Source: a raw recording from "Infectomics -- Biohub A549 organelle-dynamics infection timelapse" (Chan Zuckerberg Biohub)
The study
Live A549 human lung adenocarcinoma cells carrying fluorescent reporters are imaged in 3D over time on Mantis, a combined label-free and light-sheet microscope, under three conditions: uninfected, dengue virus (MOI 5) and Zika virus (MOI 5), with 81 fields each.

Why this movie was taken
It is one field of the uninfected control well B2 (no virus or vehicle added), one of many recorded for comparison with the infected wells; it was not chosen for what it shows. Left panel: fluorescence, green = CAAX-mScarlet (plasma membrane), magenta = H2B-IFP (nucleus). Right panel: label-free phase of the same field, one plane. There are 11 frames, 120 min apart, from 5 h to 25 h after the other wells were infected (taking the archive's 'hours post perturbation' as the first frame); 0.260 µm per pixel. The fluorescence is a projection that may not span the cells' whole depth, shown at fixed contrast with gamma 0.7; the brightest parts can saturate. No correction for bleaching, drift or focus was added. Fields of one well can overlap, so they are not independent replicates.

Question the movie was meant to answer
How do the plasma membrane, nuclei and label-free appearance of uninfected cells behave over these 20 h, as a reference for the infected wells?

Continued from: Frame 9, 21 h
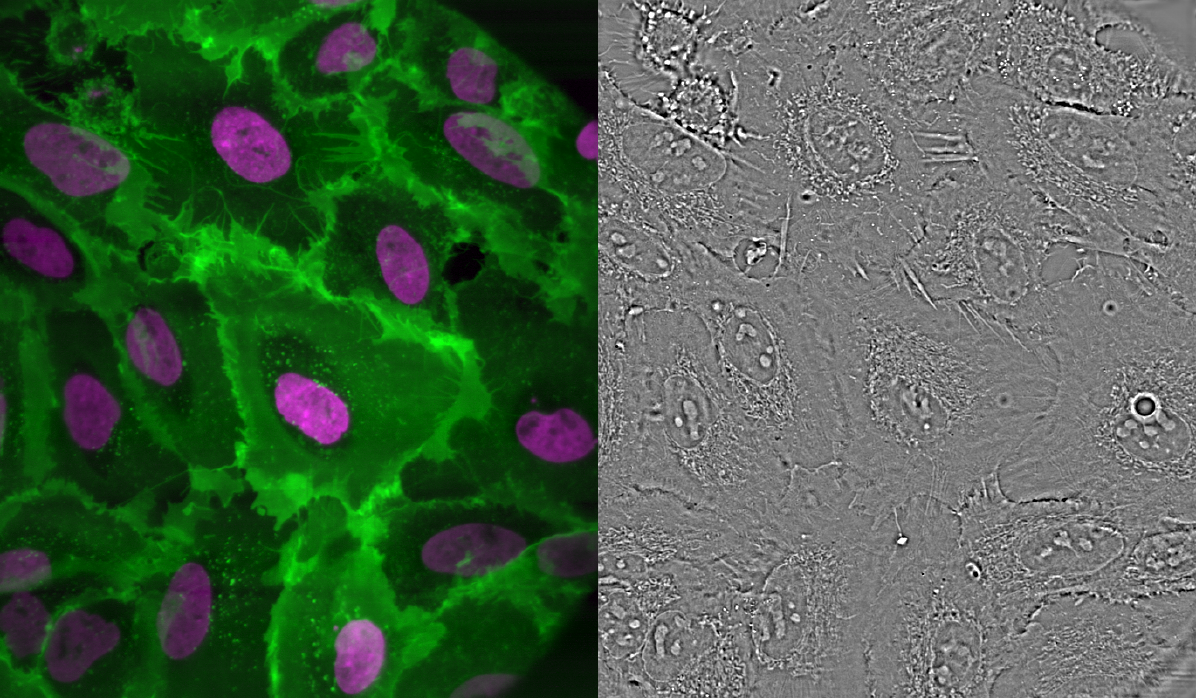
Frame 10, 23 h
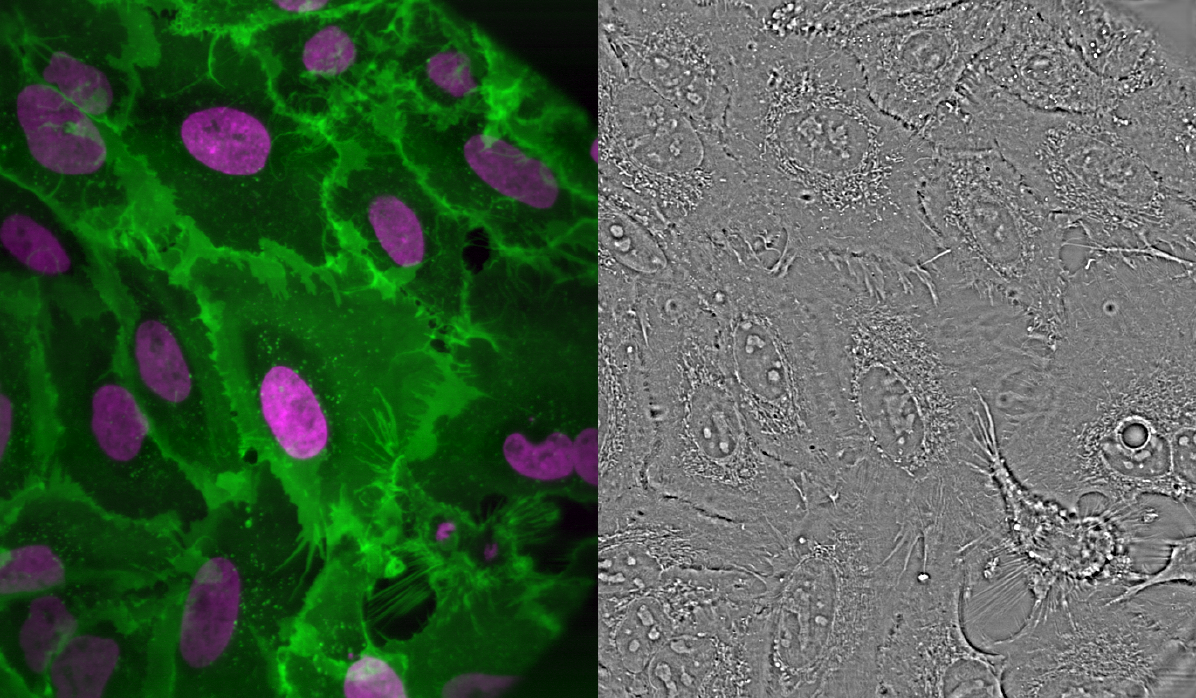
At lower right, one cell has very probably divided between frames. Its large, dim oval nucleus is gone, and two compact, brighter H2B masses now sit in a granular, raised cell body with radiating CAAX retraction fibres across the new gaps. The pairing and curved shape of the masses fit telophase. Their small size suggests some chromatin lies outside the projection, but apoptotic fragmentation also remains possible until they respread or break up.

At upper left, the two rounded bodies are gone, the gap has closed, and a flat nucleus with nucleoli lies there, overlapping its neighbour. This favours respread daughters over apoptosis, although only one candidate daughter is identifiable; the other may have left the field.

The upper sister of the 15 h division has a longer, larger nucleus and new spiky lower projections, so it keeps spreading and reshaping its margin. At right, the notched nucleus is now strongly curved around the round phase body, which moved with it; this favours a vacuole or engulfed body over loose debris.

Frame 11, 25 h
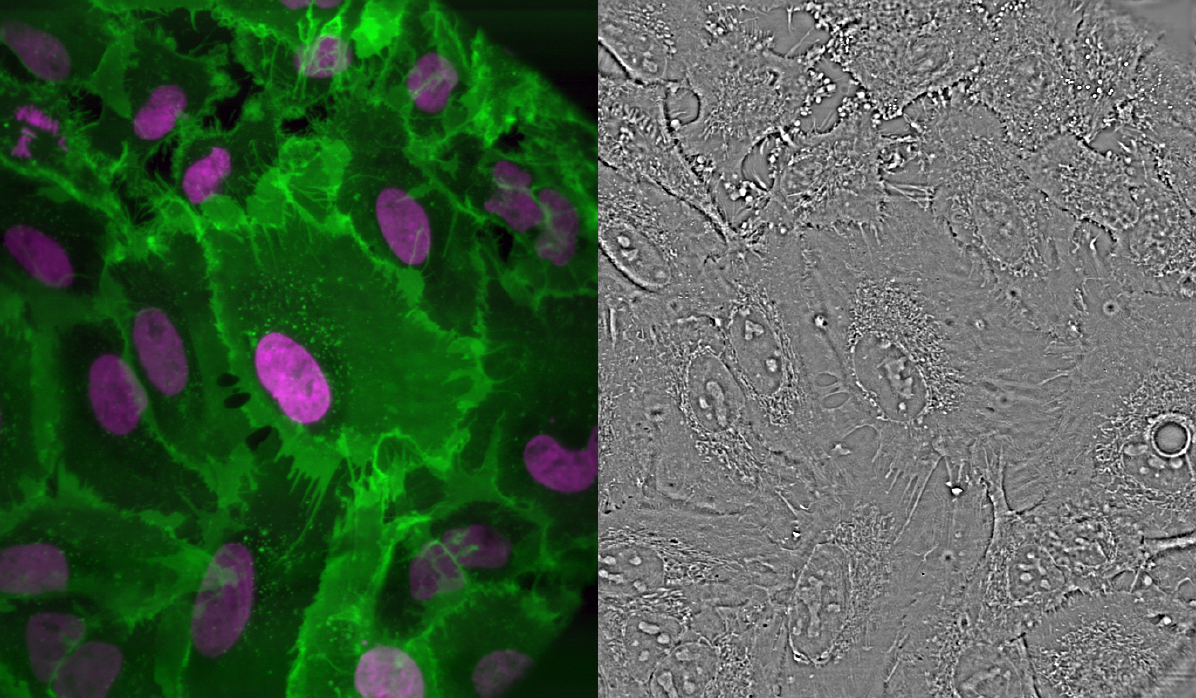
Division has become the main activity in the sheet. The lower-right cell has very probably completed mitosis: two flat, dim nuclei with nucleoli lie in respread cytoplasm where the compact H2B masses were, and the gaps there have closed, which argues against apoptosis. The top-central cell has very probably divided too, its large nucleus replaced by two smaller, angular ones with similarly strong H2B. New fibre-strung gaps there fit mitotic rounding and incomplete respreading. At upper right, two irregular nuclei in place of one elongated nucleus suggest a third division.

At upper left, one cell is caught in mitosis, its H2B condensed into ragged bars. This could be anaphase or prometaphase with unaligned chromosomes. A daughter from 21 h should not divide again so soon, so this is probably its neighbour, unless the earlier division reading was wrong.

The upper sister of the 15 h division remains in interphase and spreads broadly, with CAAX puncta, probably endosomes, gathered beside its nucleus. Small holes at its left border show that tension still opens contacts.

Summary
The A549 cells form a flat, motile sheet that keeps its cover by balancing spreading against contractile tension while cells divide. CAAX-mScarlet shows fringed, overlapping borders and retraction fibres, and H2B-IFP shows mostly smooth interphase nuclei. At 5 h, two rounded cells sat beside a gap; flat cells had replaced them by 7 h, so they were probably daughters. From 7 to 13 h, cells exchanged neighbours and closed the early gaps, while smaller holes opened elsewhere, and one lower-left cell very probably divided by 11 h. Between 13 and 15 h, the large bright-H2B cell very probably divided, leaving two sisters joined by an H2B thread and torn gaps that had mostly closed by 17 h. A top cell with mottled H2B at 13 h also very probably divided, since two nuclei of equal size lay there by 19 h. A rounded pair at 21 h was gone by 23 h, its fate only partly traceable. Condensed masses at lower right at 23 h became two flat nuclei by 25 h, when two more divisions were likely and another cell was in mitosis.

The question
The movie answers it partly. Uninfected membranes ruffle, overlap, retract and reseal throughout, as the gaps at 5, 15 and 21 h and their later closure show. Interphase nuclei keep nucleoli and mostly smooth outlines, but turn, notch and change shape. In phase, granules stay around nuclei, while rounding, gaps and bright granules appear near dividing or presumed dividing cells (5, 21, 23 and 25 h). H2B threads, specks beside nuclei and a growing vacuole-like body also occur without virus. Such features alone should therefore not be read as viral damage. No death was clearly seen. One field, 2 h sampling, cells crossing its edge and an incomplete projection, in which nuclei can lose part of their H2B signal for one frame, prevent reliable division or death rates. Most nuclei also lost a quarter or more of their H2B signal between 5 and 7 h, probably an imaging effect such as bleaching. No infected cells are shown here for comparison.

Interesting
1. Two nuclei carried long-lived H2B threads. One thread joined the two sisters, stretching from about 12 µm at 15 h to 23 µm at 17 h, bowed but still traceable at 19 h and only partly traceable at 21 h, with a phase-bright body on it from 17 h. The other left the right-hand nucleus from 11 to 19 h, with a small H2B speck on that nucleus's far side. Chromatin bridges from segregation errors are the likeliest reading, and the specks may be micronuclei. Confidence is fairly high for the threads and moderate for their being DNA, because H2B can also occupy a cytokinetic bridge without DNA (PMC6912571). Test it with a DNA dye, full-depth H2B imaging every few minutes, and lamin and DNA-damage markers.

2. A round phase body beside the right-hand nucleus grew from about 2 µm at 15 h to 3 µm at 19 h, 5 µm at 21 h and 9 µm at 25 h, indenting the nucleus from 21 h. Growth and deformation are clear; the body's identity is not. Its dark centre while small, opposite to bright nucleoli, favours a fluid-filled vacuole over a lipid droplet. Test it with lysosome, lipid and fluid-uptake dyes in 3D.

3. Gaps repeatedly accompanied probable divisions (11, 15, 23 and 25 h), suggesting that mitotic rounding tears contacts which spreading daughters reseal. Confidence is moderate, because migration opened holes too. Test it by tracking gap area around many mitoses, with and without ROCK or myosin inhibition.

